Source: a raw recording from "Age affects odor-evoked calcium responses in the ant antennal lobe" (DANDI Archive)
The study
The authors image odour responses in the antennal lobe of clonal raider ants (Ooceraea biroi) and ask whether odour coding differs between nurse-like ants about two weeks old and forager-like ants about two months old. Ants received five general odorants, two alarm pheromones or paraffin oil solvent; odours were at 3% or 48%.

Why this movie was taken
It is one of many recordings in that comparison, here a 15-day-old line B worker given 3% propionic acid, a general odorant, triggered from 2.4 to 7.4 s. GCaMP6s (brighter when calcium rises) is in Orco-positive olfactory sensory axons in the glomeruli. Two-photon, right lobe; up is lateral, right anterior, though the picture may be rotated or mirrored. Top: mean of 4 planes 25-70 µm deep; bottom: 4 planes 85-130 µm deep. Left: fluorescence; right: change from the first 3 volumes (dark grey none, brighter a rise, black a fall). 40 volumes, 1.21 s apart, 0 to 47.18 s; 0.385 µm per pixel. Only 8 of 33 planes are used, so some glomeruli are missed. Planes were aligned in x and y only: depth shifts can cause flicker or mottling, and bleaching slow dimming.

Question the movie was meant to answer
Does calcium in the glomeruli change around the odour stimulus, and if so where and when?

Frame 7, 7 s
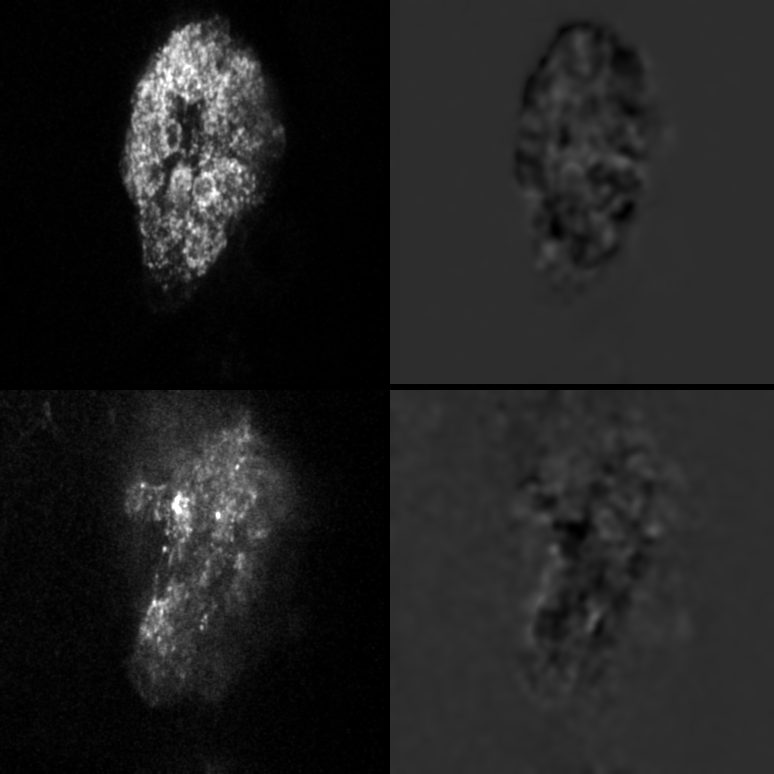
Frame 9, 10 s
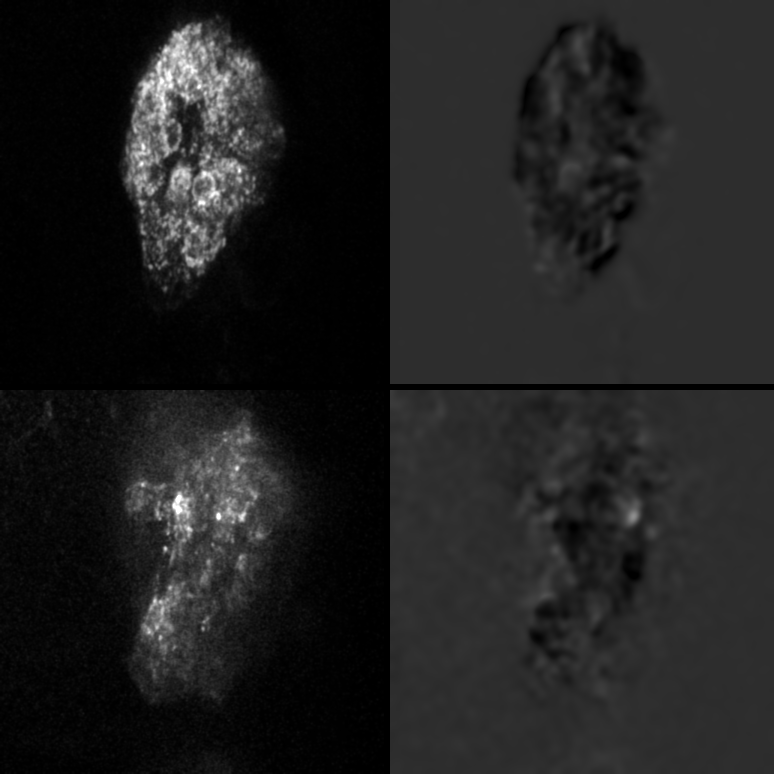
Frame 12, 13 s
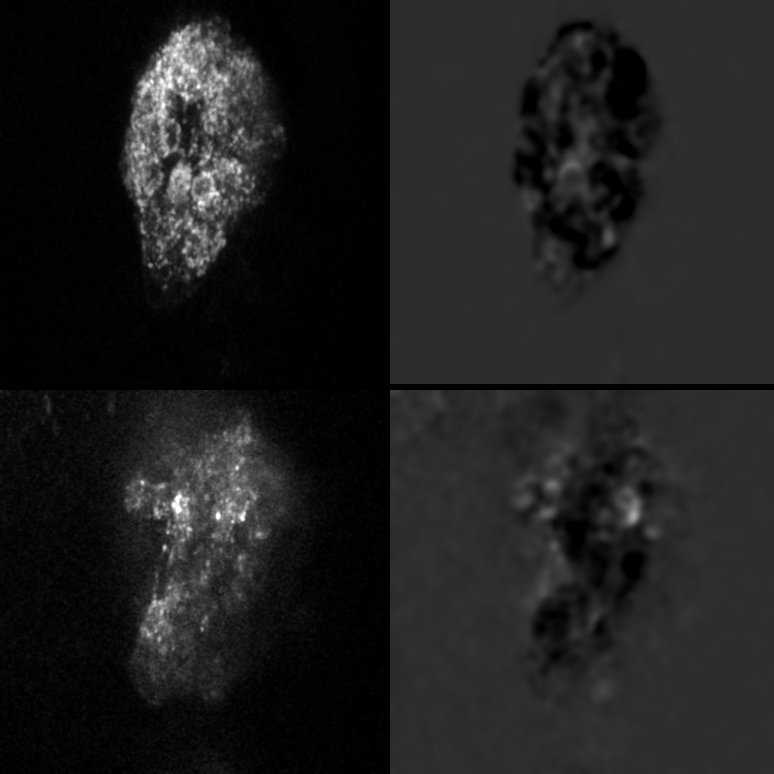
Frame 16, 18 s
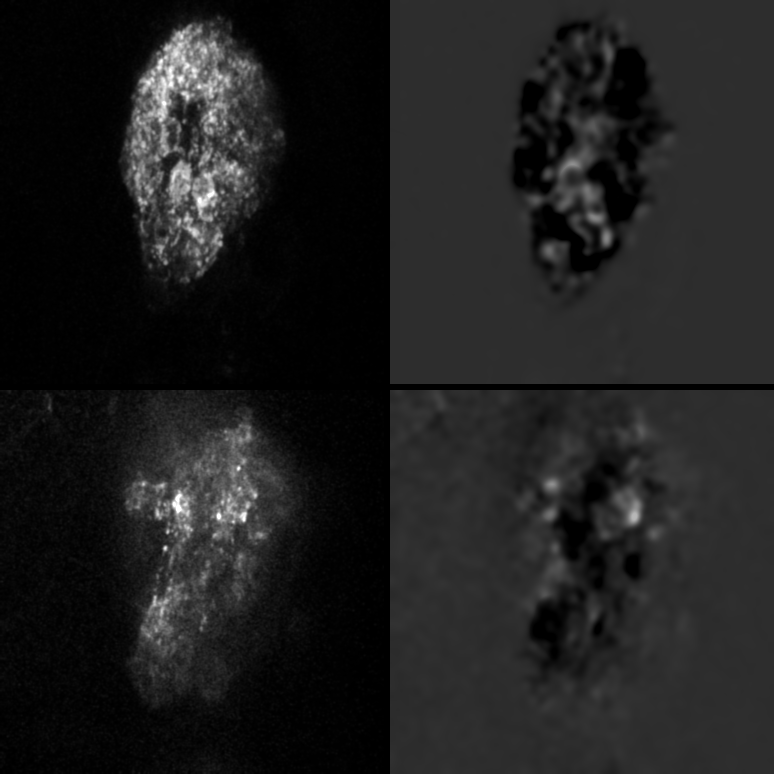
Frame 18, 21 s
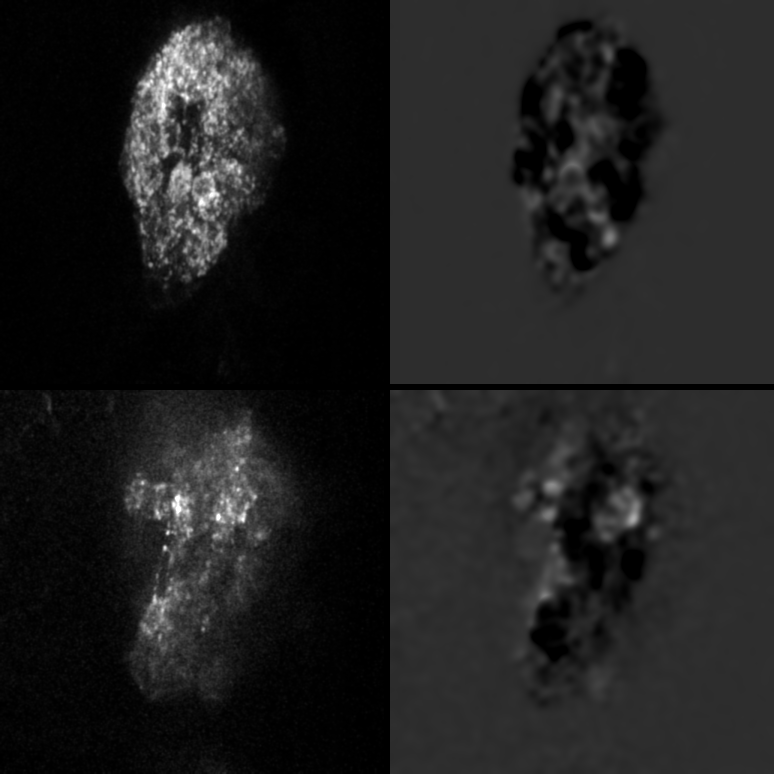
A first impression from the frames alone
Broad, slow, fully reversible fall in terminal GCaMP6s as the main shallow change after propionic acid. Seen: shallow terminals dim from 6-7 s, deepen smoothly to about 35% below rest by 15-18 s, keep their fine pattern, hold through the 18 s lobe jump, and return to rest by about 36 s. Earlier notes record the same course in this ant's other propionic acid trial and only about 7% dimming with solvent. Known: propionic acid lowers calcium in some glomeruli of Orco-expressing axons in flies (PMC5960692). Inference: resting calcium in these terminals is high enough to be lowered, and the acid suppresses their firing or interneurons inhibit their endings. The area is larger than a single small glomerulus, which leans toward a regional process such as lateral inhibition or acid quenching of the indicator. Repeatable odour-evoked movement is not excluded.

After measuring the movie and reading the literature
Acid odour reversibly dims one antennal-lobe flank
In all four propionic acid recordings opened, from three young clonal raider ants, the calcium signal of scent-nerve endings on one flank of the brain's smell centre dimmed by roughly a third in the seconds after the puff and then fully or partly recovered, which did not happen in the one solvent recording; inhibition of those endings is the likeliest but untested cause.

What could not be done comes first: the movie holds averages of 4 planes spaced 15 µm apart, without depth registration or a calcium-insensitive channel. Averaging and the fixed -25% black level make the map look starker and could turn a repeatable depth shift into a fall. A regression on gain and movement-like patterns, fitted outside the region, accounts for 10-20 of the 33 points of dimming in the main movie. It may absorb true signal, but the neural part could be nearer 13-23 points than a third.

The event itself is clear. A shallow flank patch (380 µm2) begins to dim at 6 s, reaches -36% at 16.9 s, and is back at rest by 31-35 s. Choosing the place only from other ants, the fall is found in 4 of 4 propionic acid recordings from 3 ants, 15-22 points below the rest of the lobe, with recovery of 25-41 points where the lobe recovers 1-13. The one solvent recording shows a 3-4 point excess and no event. Ant B has an unstable baseline and recovers partly. One old ant given alarm pheromone has a weaker fall there that does not recover, so the effect cannot be called specific to acid, or to youth.

Several tests speak against movement as the whole cause. The texture is retained and scales with the mean. Two lobe-wide jumps hardly change the patch, and it recovers while the lobe pattern stays displaced. Shallow and deep changes are not reciprocal overall. Against this, at a deep spot in this ant the shallow pixels dim while the deep ones brighten, in both acid trials, as a depth shift could do; the other two ants dim without it. Other dark patches in the main movie never recover and are probably displacement, so the black map should not be read as response throughout.

The best reading is lower calcium in a regional group of sensory terminals. That it is inhibition is inferred. Whether it starts at receptors on the antenna or at interneurons is untested.

The nearest known result is the source paper's own very small negative deflection to propionic acid in two focal glomeruli of young ants at 48%. Flies show negative responses to the same acid in some glomeruli, and Camponotus output neurons show slow falls. What is left as new is the breadth, size, slowness and repeat across three ants at 3%, with figures and supplements unseen. Depth-registered analysis of all 33 planes in every trial would settle the movement question from existing data.

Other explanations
1. Odour-evoked depth movement or deformation (about 25%). For: the regression result; persistent displaced patches; lobe edge darkens at frames 7-9; shallow-dim/deep-bright reversal at the deep spot in this ant. Against: retained texture, insensitivity to two jumps, recovery while pattern stays displaced; no overall shallow-deep reciprocity (pixel correlations -0.05 to 0.22 in acid movies) and only weak dependence of the fall on deep/shallow brightness (r -0.04 to -0.34); ants B and C fall without the deep rise. Settled only by depth registration of all 33 planes, not available here.
2. Acid quenching of GCaMP6s (about 8%). For: propionic acid is a permeant weak acid; the rest of the lobe also falls 13-21%. Against: regional; buffered saline perfuses the brain; the old ant given a non-acid pheromone also dims there (-17% v -1% rest), though without recovery.
3. Bleaching or drift (<2%): recovery rules out bleaching; yet the solvent movie's box is also among its more dimmed boxes (lowest 5-10%, by 3-4 points), so the place is slightly prone to dimming.
4. Lateral presynaptic inhibition versus direct receptor inhibition: not separable; no drug or sensillum data.

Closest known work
Nearest: PMC11265976 (opened): same dataset; very small negative propionic acid deflection in two focal glomeruli of young ants at 48%. New here: a broad, large, slow flank fall at 3%.
PMC5960692 (opened at passages): propanoic and acetic acid give negative responses in some glomeruli of fly olfactory axons/dendrites during the stimulus; same acid; different insect, faster.
PMC2841603 (opened at passages): 12% of Camponotus responses are calcium falls, usually slower than rises; ant, but projection neurons and other odours, minimum within about 1 s of odour offset.
PMC6957311 (opened at passages): stereotyped odour-evoked chloride inhibition in fly sensory terminals; possible mechanism.
PMC5676773 (opened at passages): direct odour inhibition of constitutively active fly receptors; possible mechanism.
PMC6660600 (abstract only): odorants inhibit a mosquito receptor.
PMC10334690 (Hart 2023; could not be opened; may contain related traces).

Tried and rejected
First boxes in other ants used misread coordinates. Hand-placed boxes were chosen by their own fall, so were replaced by affine transfer and then by leave-one-ant-out selection. Non-recovering dark patches were rejected as responses. The pairing of deep excitation with flank inhibition was dropped as a general claim: 2 of 2 trials in this ant, 0 of 2 other ants. Specificity to acid was dropped: an old ant given alarm pheromone shows a weaker fall, and no other odour in a young ant was tested. My earlier statement that there is no deep reversal holds for the box, not for the deep spot. Fuller depth registration could not be run: only averages of 4 planes are available. Resting activity in adult ant axons was not established (a check is a pupal abstract).

